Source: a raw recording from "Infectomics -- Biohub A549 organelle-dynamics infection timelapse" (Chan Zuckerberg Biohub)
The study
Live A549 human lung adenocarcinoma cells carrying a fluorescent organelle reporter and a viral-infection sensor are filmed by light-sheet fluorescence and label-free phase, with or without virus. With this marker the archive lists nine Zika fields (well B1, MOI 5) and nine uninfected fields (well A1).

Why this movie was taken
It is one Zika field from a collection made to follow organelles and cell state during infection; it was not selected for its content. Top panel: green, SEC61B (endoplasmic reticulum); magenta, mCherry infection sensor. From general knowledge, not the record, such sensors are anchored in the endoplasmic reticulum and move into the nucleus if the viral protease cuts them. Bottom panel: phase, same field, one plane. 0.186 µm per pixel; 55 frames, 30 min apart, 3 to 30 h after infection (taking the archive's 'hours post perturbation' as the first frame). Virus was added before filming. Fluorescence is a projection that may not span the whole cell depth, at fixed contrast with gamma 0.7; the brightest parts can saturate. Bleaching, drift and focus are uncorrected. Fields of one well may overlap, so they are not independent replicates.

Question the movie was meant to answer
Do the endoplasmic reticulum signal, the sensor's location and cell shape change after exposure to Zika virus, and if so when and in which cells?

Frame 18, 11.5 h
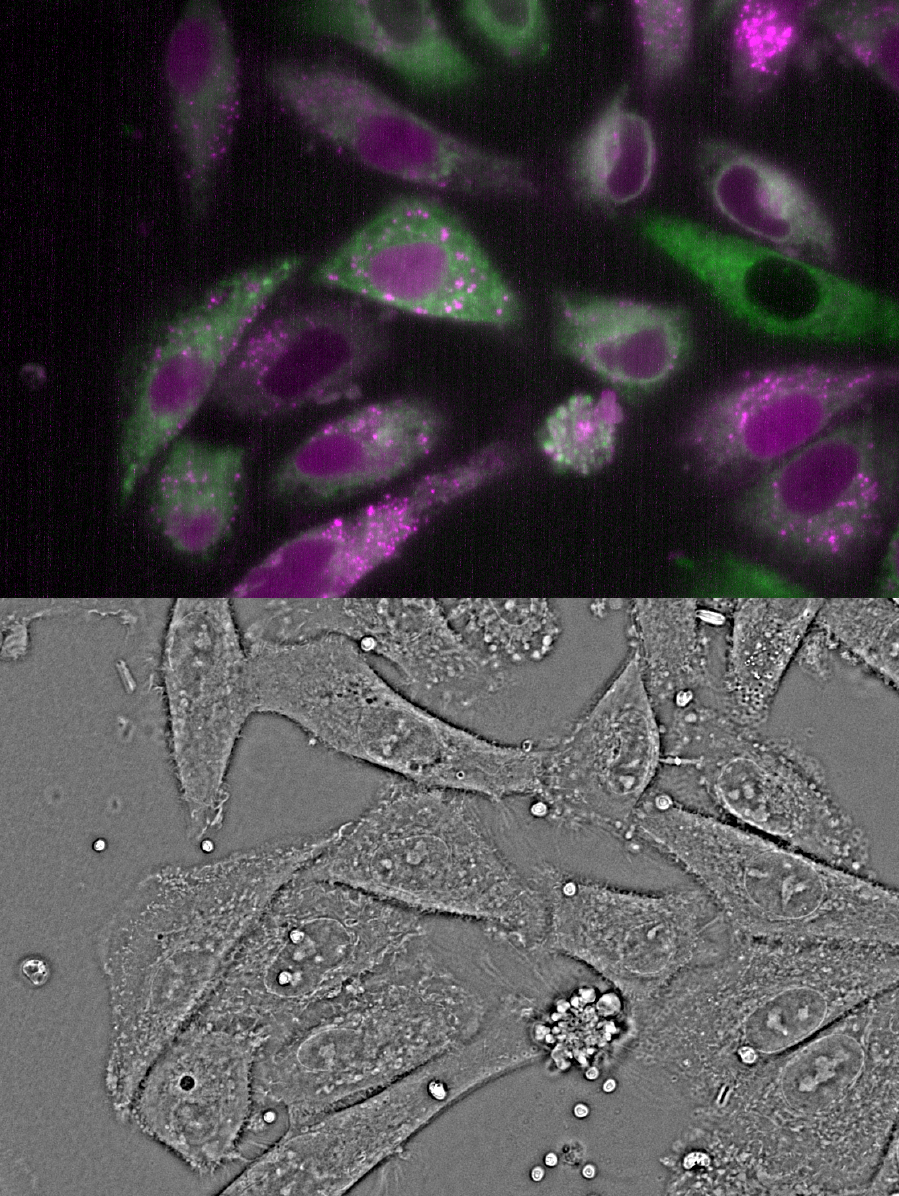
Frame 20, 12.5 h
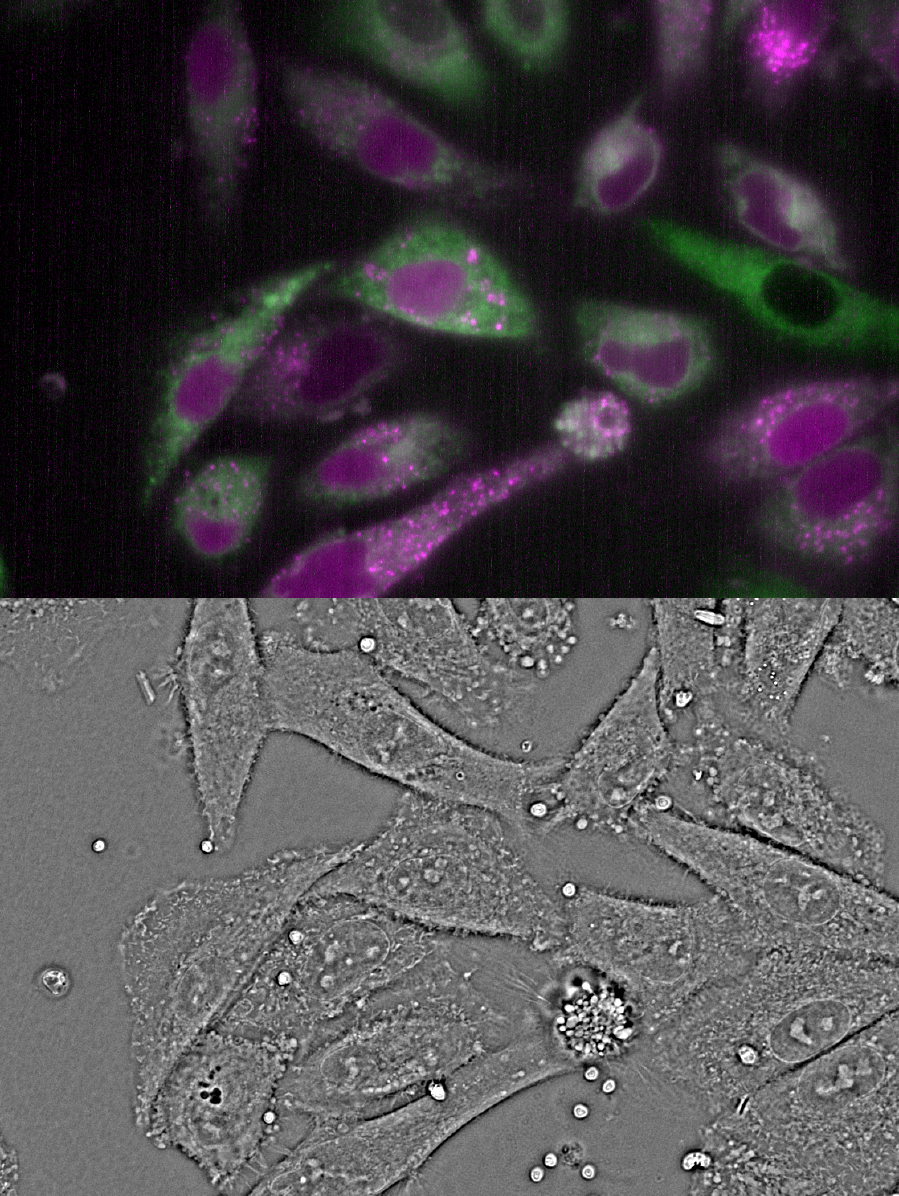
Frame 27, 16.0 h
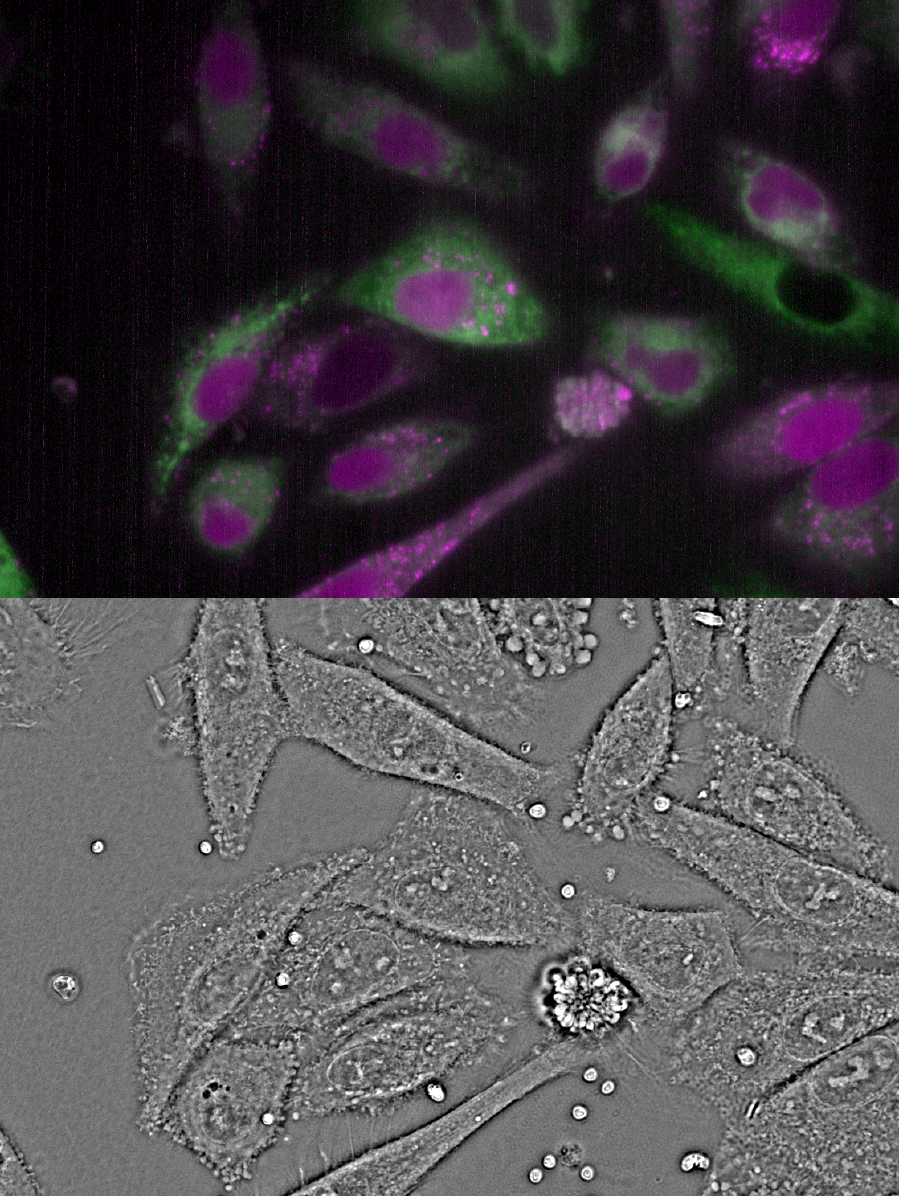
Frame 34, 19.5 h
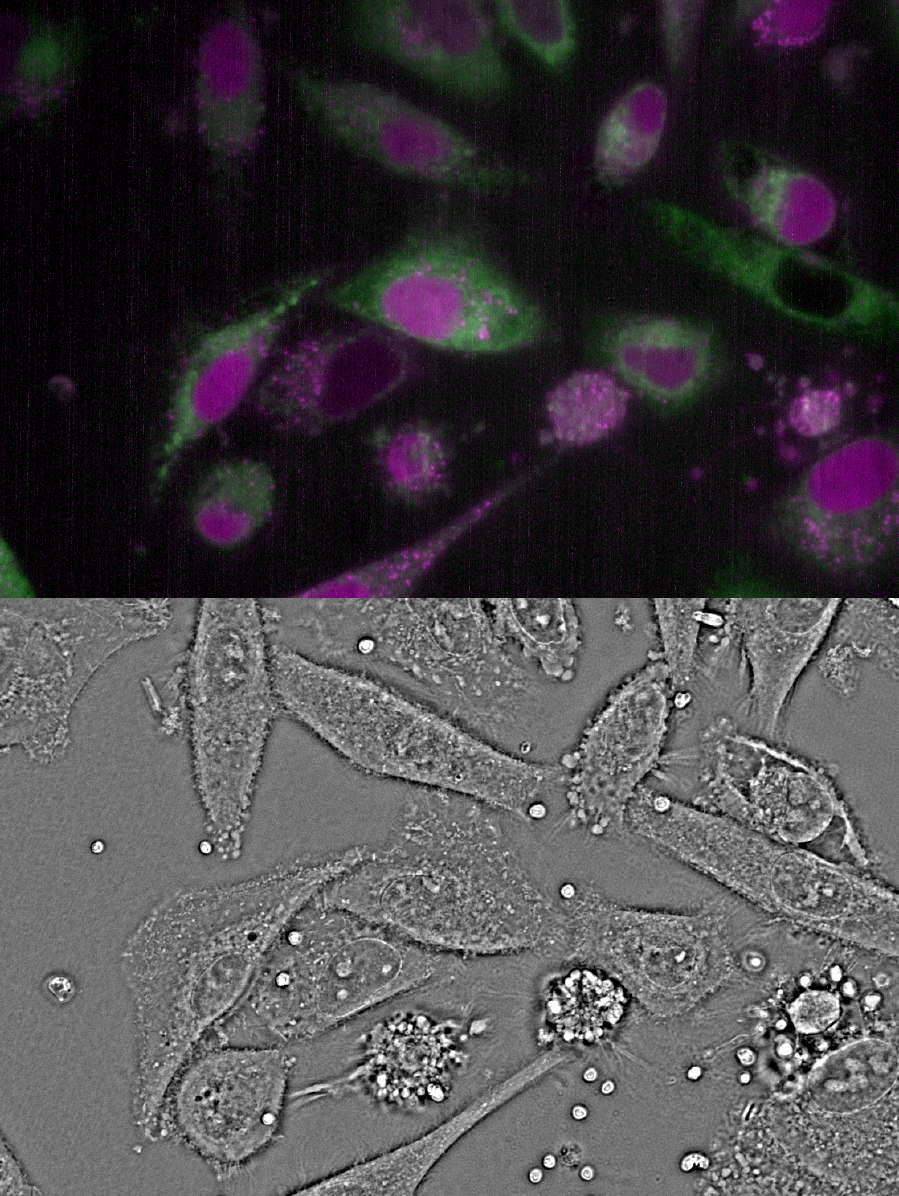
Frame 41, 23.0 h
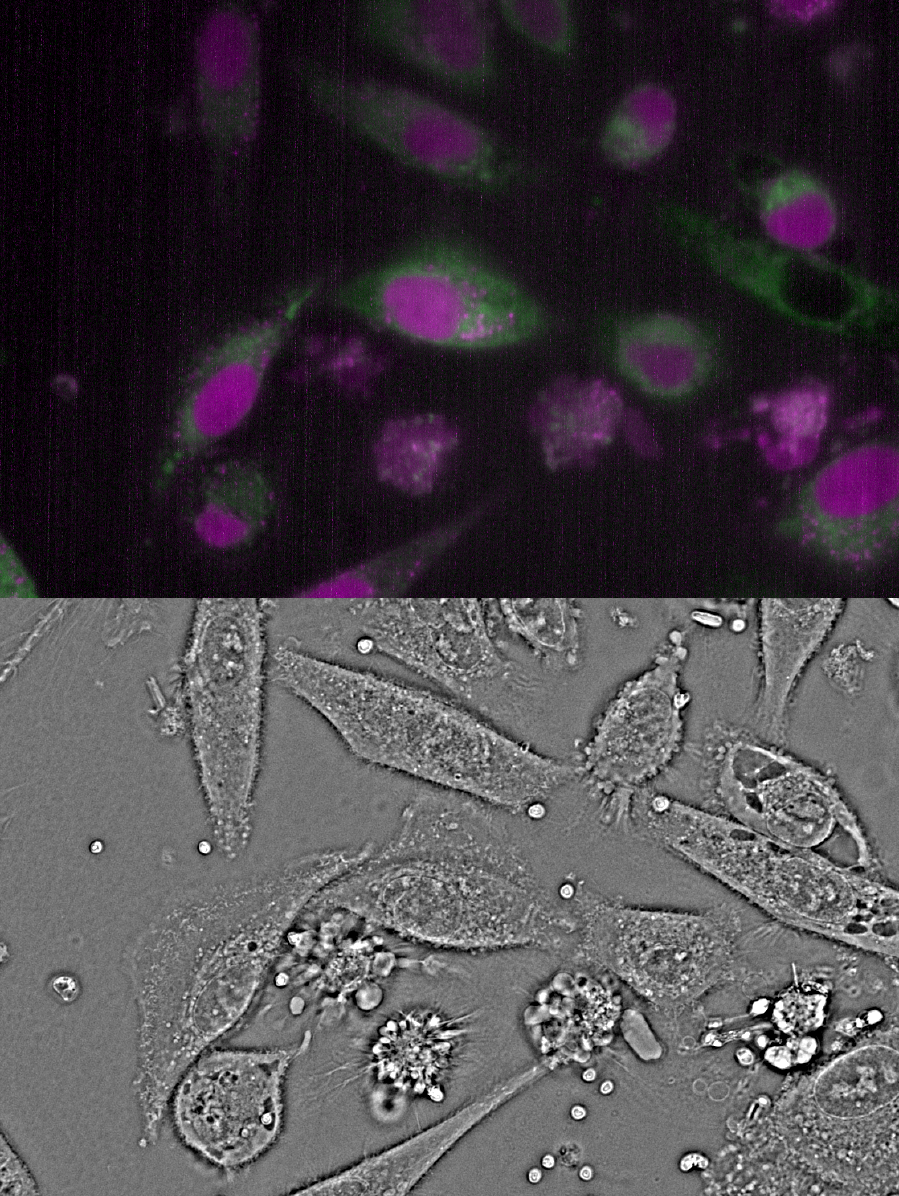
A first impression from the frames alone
One-sided ER mass indents the nucleus in both daughters soon after division, long before vacuoles open. Seen: by about 11.5-12.5 h, within roughly two hours of rounding, both daughters hold a dense SEC61B patch that also carries sensor in a nuclear concavity. In one it stays and ends as a rounded mass against a half-moon nucleus; cavities open only from about 17 h. Known: Zika replication membranes gather on one side of the nucleus. Inference: mitotic ER and centrosome reassembly may seed or speed the compartment, or infection was inherited. The order (ER cap, then nuclear displacement, then cavities) is the most virus-like sequence here. A normal post-mitotic ER or Golgi-centred patch that simply never relaxes is the main alternative.

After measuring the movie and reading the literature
Post-division ER caps denting nuclei also occur uninfected
After a Zika-exposed cell divides, both daughters have a dense patch of endoplasmic reticulum denting the nucleus, but two of three uninfected daughter pairs examined show such a patch too (one keeps it for about 22 hours), so the early dent alone is not a sign of virus, whereas the later filling of the nucleus with the infection sensor was seen only in Zika fields.

What could not be tested comes first: there is no viral, Golgi or centrosome label, and divided and undivided cells were not timed against each other. What follows about cause is inference.

The first reader saw something real, in 2 of 2 daughters of one division. The upper-right cell rounds at 10.0 h, is two bodies at 10.5 h, and by 11.5-12.5 h each daughter has a one-sided SEC61B patch in a nuclear dent, visible in the ER channel alone.

The early dent is not specific to virus. Of three uninfected pairs examined, two show it: one from 1-2 h after division to about 22 h, one relaxing within hours in the better-seen daughter. A third has no clear lasting dent. In a second Zika pair the dent appears at only 4-5.5 h after infection, and the nuclear sensor rises later. The simplest reading is the normal rebuilding of the cell centre after mitosis; compact Golgi at the centrosome in G1 is known. Against it, the main daughters' first nucleus/cap sensor ratios (0.38-0.59) lie mostly above the control pair's 0.24-0.40, so infection may already have begun.

Later steps differ more from controls. In the right daughter the ratio rises from about 0.4 at 11.5 h to 1.45 at 22.5 h, cavities open from about 17.5 h, and a compact ER mass abuts a half-moon nucleus. The left daughter's sensor also rises, but its patch crosses the nucleus and no large cavities are seen to 20.5 h. Compact ER masses beside sensor-filled nuclei occur in both other Zika fields and in none of three uninfected fields, by eye. A flattened or kidney-shaped nucleus alone does occur uninfected, and many sensor-positive Zika nuclei lack an obvious cap. The later state resembles the one-sided flavivirus compartment already reported in A549 cells and elsewhere.

Nothing shows that division seeds it. A binucleate Zika cell forms a rounded ER mass without dividing in view, a neighbour is capped from frame 1, and the mother had a one-sided ER mass before rounding. Projection could fake a dent where ER lies over the nucleus, most plausibly in the left daughter and the mother, less so in the sharply rimmed right daughter.

What stays open is whether the virus uses the ordinary cap as its site. Divisions were picked by eye, and fields of one well are not independent.

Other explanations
(a) The early cap is already viral in these daughters, formed anew or inherited from an infected mother: about 20%. For: mother has a one-sided ER mass and ER over a crescent-like nucleus before rounding; early sensor ratios are somewhat above most control values. Against: similar caps uninfected; the maternal mass is diffuse and ER is spread at frames 15-16.
(b) Mitosis seeds or speeds the viral compartment (a separate question that may be true with 1 or a): about 8%. For: in both Zika pairs cap passes into the later state. Against: a binucleate Zika cell forms a rounded ER mass without dividing in view; no timing test.
(c) Projection or display artefact: under 5% for the right daughter. A projection can put ER lying over a nucleus into an apparent dent, which matters most for the left daughter's crossing patch and the mother at frames 13-14. It is unlikely for the right daughter, whose rim is sharp in the ER channel over many frames.

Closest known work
Nearest opened: PMC13288479 (passages): Zika and West Nile replication vesicles and modified ER cluster on one side of the nucleus at the MTOC in A549 cells; for West Nile about 16% of infected cells at 16 hpi, 65% at 24, 80% at 40. Same: cell line, one-sided ER-rich mass, time range. Differs: immunofluorescence; passages read do not follow divisions. Left as new: only the live sequence in a few daughters, with no cause shown.
PMC10754076 (opened, passages): live flavivirus ER clusters converge into perinuclear main compartments with dsRNA and NS proteins. Same: live ER concentration. Differs: no mitosis in passages read; reports independence from microtubules.
PMC13517270 (opened, passages): Zika compartment forms around the centrosome at the nuclear edge, recruits ER and Golgi, usually toroidal. Same: site. Differs: no division order in passages read.
PMC9640912 (opened, passages): ER-anchored protease sensor plus ER marker; in dengue, nuclear sensor correlates with perinuclear ER rise, not in mock. Same: reporter logic. Differs: dengue, U2OS.
PMC7290758 (opened, passages): compact centrosome-associated Golgi in G1 in uninfected RPE1. Same: basis for an ordinary cap. Differs: Golgi, not ER or dent.
PMC8699624 (abstract only): toroidal Zika viroplasm organised by microtubule centres.

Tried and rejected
Nuclear segmentation by sensor/ER ratio fitted most right-daughter frames but clipped the larger control nuclei at the search disc; control solidity and all cap/opposite ratios were dropped, the latter because the far sector often left the cell. Flood-fill segmentation fitted early control and field_B_1_000001 nuclei but failed or under-filled many others. Its control ratios run 0.23-0.59, the highest from under-filled outlines; it also gave right-daughter ratios of 0.70 (frame 18) and 0.98 (frame 22) from part of the nucleus, higher than a check, so the exact timing of the early rise depends on segmentation. Control nuclei are larger than the main daughters', so the pairs are not size-matched. Not done: census of all divisions, a measured compaction index, comparison of dent depth between conditions.

